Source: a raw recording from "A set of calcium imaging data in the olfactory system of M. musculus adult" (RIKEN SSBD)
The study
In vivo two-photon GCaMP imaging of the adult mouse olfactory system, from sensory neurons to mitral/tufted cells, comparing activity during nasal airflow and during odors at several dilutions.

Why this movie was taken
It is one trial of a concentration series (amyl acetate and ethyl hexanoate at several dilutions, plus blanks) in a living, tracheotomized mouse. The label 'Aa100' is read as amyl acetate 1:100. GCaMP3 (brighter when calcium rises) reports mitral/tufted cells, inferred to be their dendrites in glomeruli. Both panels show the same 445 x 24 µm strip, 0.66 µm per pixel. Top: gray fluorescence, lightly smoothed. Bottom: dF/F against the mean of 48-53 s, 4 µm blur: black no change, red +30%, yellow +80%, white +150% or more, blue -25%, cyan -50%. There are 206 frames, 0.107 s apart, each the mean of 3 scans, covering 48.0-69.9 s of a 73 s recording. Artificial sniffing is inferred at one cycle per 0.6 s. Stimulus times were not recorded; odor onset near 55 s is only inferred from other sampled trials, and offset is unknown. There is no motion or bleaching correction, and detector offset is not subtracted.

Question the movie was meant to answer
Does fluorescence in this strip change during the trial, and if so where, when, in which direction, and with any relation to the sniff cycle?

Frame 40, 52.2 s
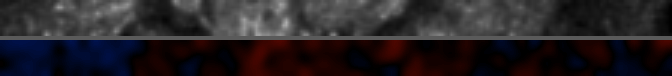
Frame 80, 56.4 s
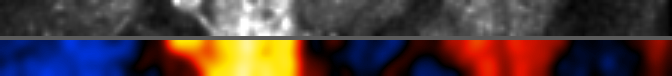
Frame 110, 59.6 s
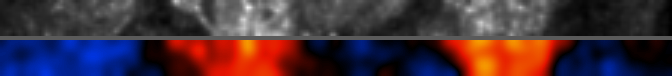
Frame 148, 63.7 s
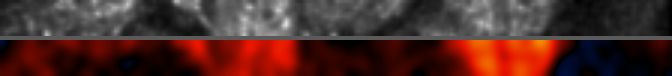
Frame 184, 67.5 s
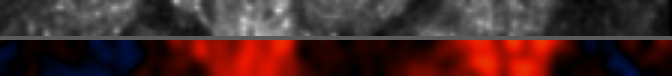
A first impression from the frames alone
Odor lowers both the mean signal and the sniff rhythm, then both return within a second. Seen: the tuft falls about 15% below baseline at about 55 s, its swing shrinks from about 5% to 1-2%, and mean and rhythm recover at 61.0-61.8 s while the right-of-centre glomerulus followed sniffs throughout. Losing the rhythm as well as the mean suggests that airflow-evoked input is blocked, not merely offset by added inhibition. Inference: receptor-level antagonism by amyl acetate, presynaptic inhibition of sensory terminals, or inhibition of the tuft. A blank trial shows a sag of about 10% but largely keeps its rhythm, so the lost rhythm is the more odor-specific part.

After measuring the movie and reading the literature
Odor silences a glomerulus and its sniff rhythm
In one trial, probably during amyl acetate 1:100, one glomerulus in the mouse olfactory bulb dimmed and lost about three quarters of its sniff-by-sniff rhythm, but it looks the same after a different odor ends, so the lost rhythm does not show how its input was silenced.

Tests that cannot be run come first: there is one trial at this dilution, one animal, no sensory-axon imaging, no drug and no airflow record. Cause is therefore inference.

What is seen is firm. Each glomerulus here holds mitral/tufted dendrites that brighten and dim with the artificial sniff. In the amyl acetate 1:100 trial the leftmost tuft falls within about half a second at 55 s, by 25-27% on the gray panel or 18% on the dF/F panel, and returns at 61.2-61.8 s. Its sniff swing drops to 0.28 of its starting value and recovers. All 24 tiles of the tuft dim and 23 of 24 lose over 40% of their rhythm. Drift in sniff frequency does not explain it, nor do motion, saturation or repeated frames. Another tuft follows the sniffs strongly in the same seconds.

The reader inferred blocked airflow input because rhythm went as well as mean. That does not follow. The same tuft enters a similar state after ethyl hexanoate in 2 of 2 trials: mean about -30%, little rhythm. A line relating swing to mean, fitted without the amyl acetate odor period, predicts 2.95±1.06 there and 2.66 was observed. A tuft held near its floor would lose rhythm whatever silenced it.

Measurements against this reading matter. Drop both ethyl hexanoate movies and the line predicts 5.24±1.18, about 2 SD too much rhythm, so odor may remove more rhythm than a modest sag would. Only two windows fill the middle of the range, and the blank implies a different floor. Sensory input may also be silent after ethyl hexanoate. The rhythm loss is non-diagnostic; a floor is not proven. Nor is the blank clean: it loses 30% of rhythm with its sag.

Mechanism stays open. Suppression at 1:100 but not 1:2700, excitation by a related ester, and onset in the same frame as a neighbour's excitation suit receptor antagonism. Inhibition recruited at high concentration also fits, though not simply from the two visible excited tufts, which respond more at 1:2700.

The central tuft loses rhythm in 4 of 4 odor trials and little in the blank. In three of those its mean has sunk near its normal trough, so a floor could explain them too; only the 1:100 trial shows no fall, and stray light could mask one.

The nearest opened paper, PMC11908152, reports M/T glomeruli suppressed by odor with concentration dependence; PMC6597857 describes inhalation-linked suppression limited by baseline. What is left is one tuft's swing measured beside its mean. The likely source paper could not be read. I score this a new case of a known kind.

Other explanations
1. Direct antagonism or inverse agonism at the sensory receptor: about 30%. For: the tuft's half-fall is in the same 0.107 s frame (55.16 s) as the half-rise of the x 215-290 tuft; recovery starts about 0.2 s after the inferred offset; suppression at 1:100 but not 1:2700; the related ester excites it. Against: a similar state follows Ehx with no amyl acetate expected; recordings are postsynaptic. Same-frame onset does not exclude fast inhibition.
2. Lateral inhibition from the two visible excited tufts: poor fit. Aa 1:2700 excites them more (x 215-290: 193 against 126%; x 455-545: 164 against 51%, 55-57 s) without suppressing the leftmost tuft, and in Aa100 the x 455-545 tuft reaches half-maximum later, at 55.58 s. Unseen glomeruli remain possible.
3. Presynaptic inhibition of terminals: about 15%, not separable; an opened paper says GABA-B reduction is largely intraglomerular.
4. Airflow or valve change: about 8% as full cause. For: the blank loses 30% of rhythm and 10-15% of mean. Against: absent at Aa 1:2700; another tuft keeps a large rhythm.
5. Motion, focus, bleaching, splicing: about 2%. Stray light from bright neighbours has the wrong sign.

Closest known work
Nearest: PMC11908152 (opened): awake M/T glomeruli; suppression grows with excitation elsewhere and with concentration, explained by inter- and intraglomerular inhibition. Same: suppressed M/T glomeruli. Differs: passages read do not separate mean from sniff amplitude. Left as new here: one tuft's sniff swing measured along with its mean under artificial sniffing.
PMC6597857 (opened): artificial inhalation; cites odor suppression in about a third of M/T cells; finds inhalation-linked suppression, including to clean air; detection depends on baseline activity. Differs: 0.25 Hz, GCaMP6f, cells.
PMC7335155 (opened): antagonism in sensory neurons and terminals; inhibitory responses seen in glomeruli. Differs: sensory neurons, mixtures. Cites Inagaki et al. 2020 (not opened).
PMC13116878 (opened): airflow contributes to basal glomerular activity; summarises Iwata 2017. Differs: no odor suppression of rhythm in passages read.
PMC12506969 (opened) airflow coding; PMC3610170 (opened) sniff-driven M/T dynamics; PMC5676773 (abstract only) fly sensory inhibition. PMC6596515 could not be opened.

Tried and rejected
Motion, duplicate frames and saturation, off-frequency noise, phase or frequency drift, a local patch driving the ROI, stopped airflow, stray light as the cause (wrong sign; adjacent dark gap +5.5%). My own draft claims withdrawn: that the mean-rhythm line proves a floor (fails when both Ehx movies are dropped), and that the central tuft's rhythm loss cannot be read off a falling mean.

